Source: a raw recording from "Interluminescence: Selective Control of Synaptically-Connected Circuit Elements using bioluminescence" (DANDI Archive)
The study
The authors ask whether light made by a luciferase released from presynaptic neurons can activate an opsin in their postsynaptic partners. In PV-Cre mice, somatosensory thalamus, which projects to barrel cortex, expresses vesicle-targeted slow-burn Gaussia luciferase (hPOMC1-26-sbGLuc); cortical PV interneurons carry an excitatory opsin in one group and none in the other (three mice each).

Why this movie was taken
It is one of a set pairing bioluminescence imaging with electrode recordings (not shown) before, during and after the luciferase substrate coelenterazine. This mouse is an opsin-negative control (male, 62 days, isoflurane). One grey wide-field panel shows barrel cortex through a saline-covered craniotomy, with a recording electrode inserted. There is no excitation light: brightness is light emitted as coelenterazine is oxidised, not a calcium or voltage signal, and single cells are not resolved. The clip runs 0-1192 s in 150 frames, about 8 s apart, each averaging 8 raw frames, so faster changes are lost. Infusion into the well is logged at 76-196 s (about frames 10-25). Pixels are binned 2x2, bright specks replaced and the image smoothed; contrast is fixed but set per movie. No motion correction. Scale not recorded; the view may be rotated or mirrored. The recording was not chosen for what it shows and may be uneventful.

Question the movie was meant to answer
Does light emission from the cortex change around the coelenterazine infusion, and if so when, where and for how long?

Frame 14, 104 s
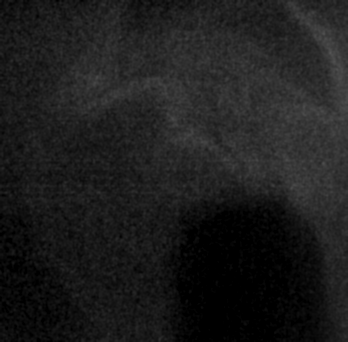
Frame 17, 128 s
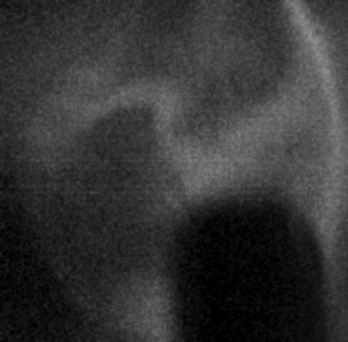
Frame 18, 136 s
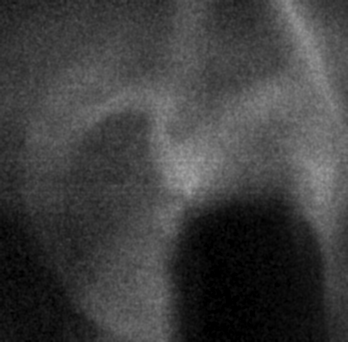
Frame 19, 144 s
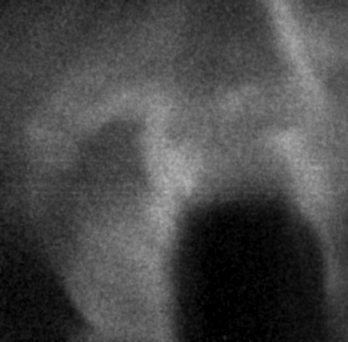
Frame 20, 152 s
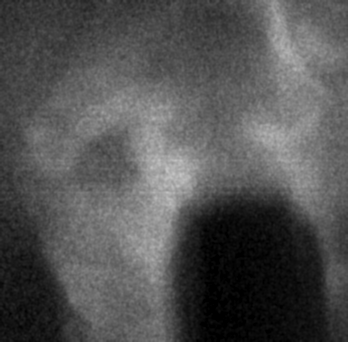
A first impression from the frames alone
The saline itself seems to glow, in streaks that fold and drift for at least a minute after infusion. Seen: from 104 s, streaks, limbs and dark lanes rearrange within 8 s intervals, extend beyond the exposed area, and keep drifting until about 272 s, after the logged infusion end at 196 s. Axon arbors and barrels cannot move like this, and diffusion would blur such edges. Inference: much early light comes from fluid, either because sbGLuc has leaked or been secreted into the well or because coelenterazine oxidises without enzyme. If enzyme is present, vesicle-targeted luciferase escapes the tissue in amounts that matter, and early light cannot be read as synaptic emission. Coelenterazine is known to emit weakly without enzyme, so both remain open. Refraction by a moving fluid surface is a third option.

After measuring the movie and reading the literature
Swirling, glowing saline supplies much early light
When the light-making chemical is infused over these mouse brains, glowing streaks swirl through the fluid above the cortex for minutes before the steady pattern of the tissue shows through (5 of 5 mice seen, all carrying the luciferase); whether the fluid glows because luciferase has escaped into it could not be tested.

What could not be tested comes first: every mouse here carries the luciferase, so nothing shows directly why the fluid glows. That it glows and moves is well supported.

In the main movie filaments of light enter at 104 s, fold round one another and leave dark lanes that drift until about 290 s, some 90 s after the logged end of infusion. Two lanes travel 96 and 88 pixels in 48 s, in the same direction, while a bright spot on the tissue rim shifts at most about 11. That spot was followed in a small window, and whole-image drift was measured only later, so the tissue control is a bound. About a millimetre in 48 s is too far for diffusion (inference). Light also extends beyond the exposed cortex, while the electrode silhouette stays dark. Eight-second averaging and binning blur such streaks but cannot carry them across the field.

Moving luminous streaks are seen in 5 of 5 movies, tracked in one; in one they precede the logged infusion. This is unsurprising, since substrate is delivered as a slow jet about 3 mm from the craniotomy edge.

The cause is open. With one nominal dose and similar camera gain in 4 of 5 movies, fluid light still spans 51 to 903 units and broadly follows late tissue brightness: rho 1 with one choice of regions, 0.9 with another. In 1 of 5 the plume brightens over cortex. These favour luciferase in the saline, at about 55-60%. Against it, substrate potency or optics could scale both signals, and decay times do not follow brightness. Native coelenterazine did not react with serum proteins in one study; superoxide remains possible.

A rough two-compartment estimate gives a fluid share of light over cortex, at frames 20-30, of 0.38-0.42 in the main movie, 0.50-0.59 in two others and 0.28-0.43 in a fourth, falling to 0.04-0.11 by frame 100; the fifth broke the model. In the main movie a paper-style circle beside the electrode rises most steeply at frames 17-22, depending on placement, as luminous limbs pass, then falls; coincidence with tissue onset is not excluded. The paper aligns on that steepest rise and describes no fluid subtraction in passages read; it argues against volume effects from cultures. Nothing here shows that fluid light drives opsins.

Secreted Gaussia luciferase glowing outside cells is known in culture (PMC3182179); the setting is what is new. Decisive tests are a mouse without sbGLuc and an assay of well saline before substrate.

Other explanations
1. Enzyme-free oxidation of CTZ in saline. For: known weak glow; fluid is bright off the cortex; no luciferase-free control; decay times do not follow brightness. Against: roughly 11-18-fold spread at one nominal dose, rank agreement with tissue light (rho 0.9-1), in-place brightening in 1 of 5. As main source about 25%; as a contribution, likely, above all in the dim main movie.
2. Non-luciferase catalysis by blood or CSF protein, or superoxide from injured tissue. For: CTZ reports superoxide (PMC4709142, PMC4927601, abstracts only). Against: native CTZ did not react with the serum proteins tested in PMC10346935. About 13%.
3. Refraction by a moving meniscus. Against: tissue spot moves at most about 11 px while lanes move about 90; light appears off the cortex. The tissue control during the swirl is a single spot in a limited window, so some lensing stays possible. As main cause about 4%.
4. Fixed tissue switching on in sequence as substrate arrives. Partly fits the ridge over cortex in frames 14-21; cannot explain streaks off the cortex or lanes crossing and leaving tissue. Real part of early light; as the whole about 3%.
5. Camera or display artefact. Averaging 8 raw frames (8 s), 2x2 binning and 1-px smoothing blur streaks but cannot displace them 90 px over successive frames; speck replacement touches single-frame points; contrast is fixed; saturation is low. Under 1%.

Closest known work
Nearest opened: PMC3182179, EMCCD video of Gaussia luciferase secreted by HeLa cells that 'rapidly diffused to the outside of the cell' and was active in conditioned medium. Same enzyme family and principle. Left as new: only the setting, bulk luminous streaks in a saline well over mouse cortex, and their overlap with the onset measure.
PMC8752598 (opened): same recordings; luminous well fluid not described in passages read.
PMC11213259 (opened): intraventricular CTZ gives choroid-plexus light spreading along the likely CTZ route; tethered luciferase, light attributed to tissue.
PMC10346935 (opened): albumin acts on CTZ analogues, not native CTZ.
PMC12175009 (opened): intravenous h-CTZ through thinned skull; no well.
PMC4709142, PMC4927601, PMC4099409 (not opened): superoxide reporting by CTZ; routes of Gaussia luciferase release.

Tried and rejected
Dense optical flow gave implausible vectors; replaced by ridge and lane tracking. Rank match with tissue light weakens from rho 1 to 0.9 with another region definition. Decay half-time as an enzyme test: not ordered by brightness. The two-compartment fluid share assumes an even saline layer and fixed scatter; it exceeded 1 in rec_16052483, so that movie's values are dropped. Drift, saturation, glare and gain checks do not explain the swirl. No luciferase-free or intact-skull movie exists to test the cause. Searches found no print account of luminous well saline over cortex.

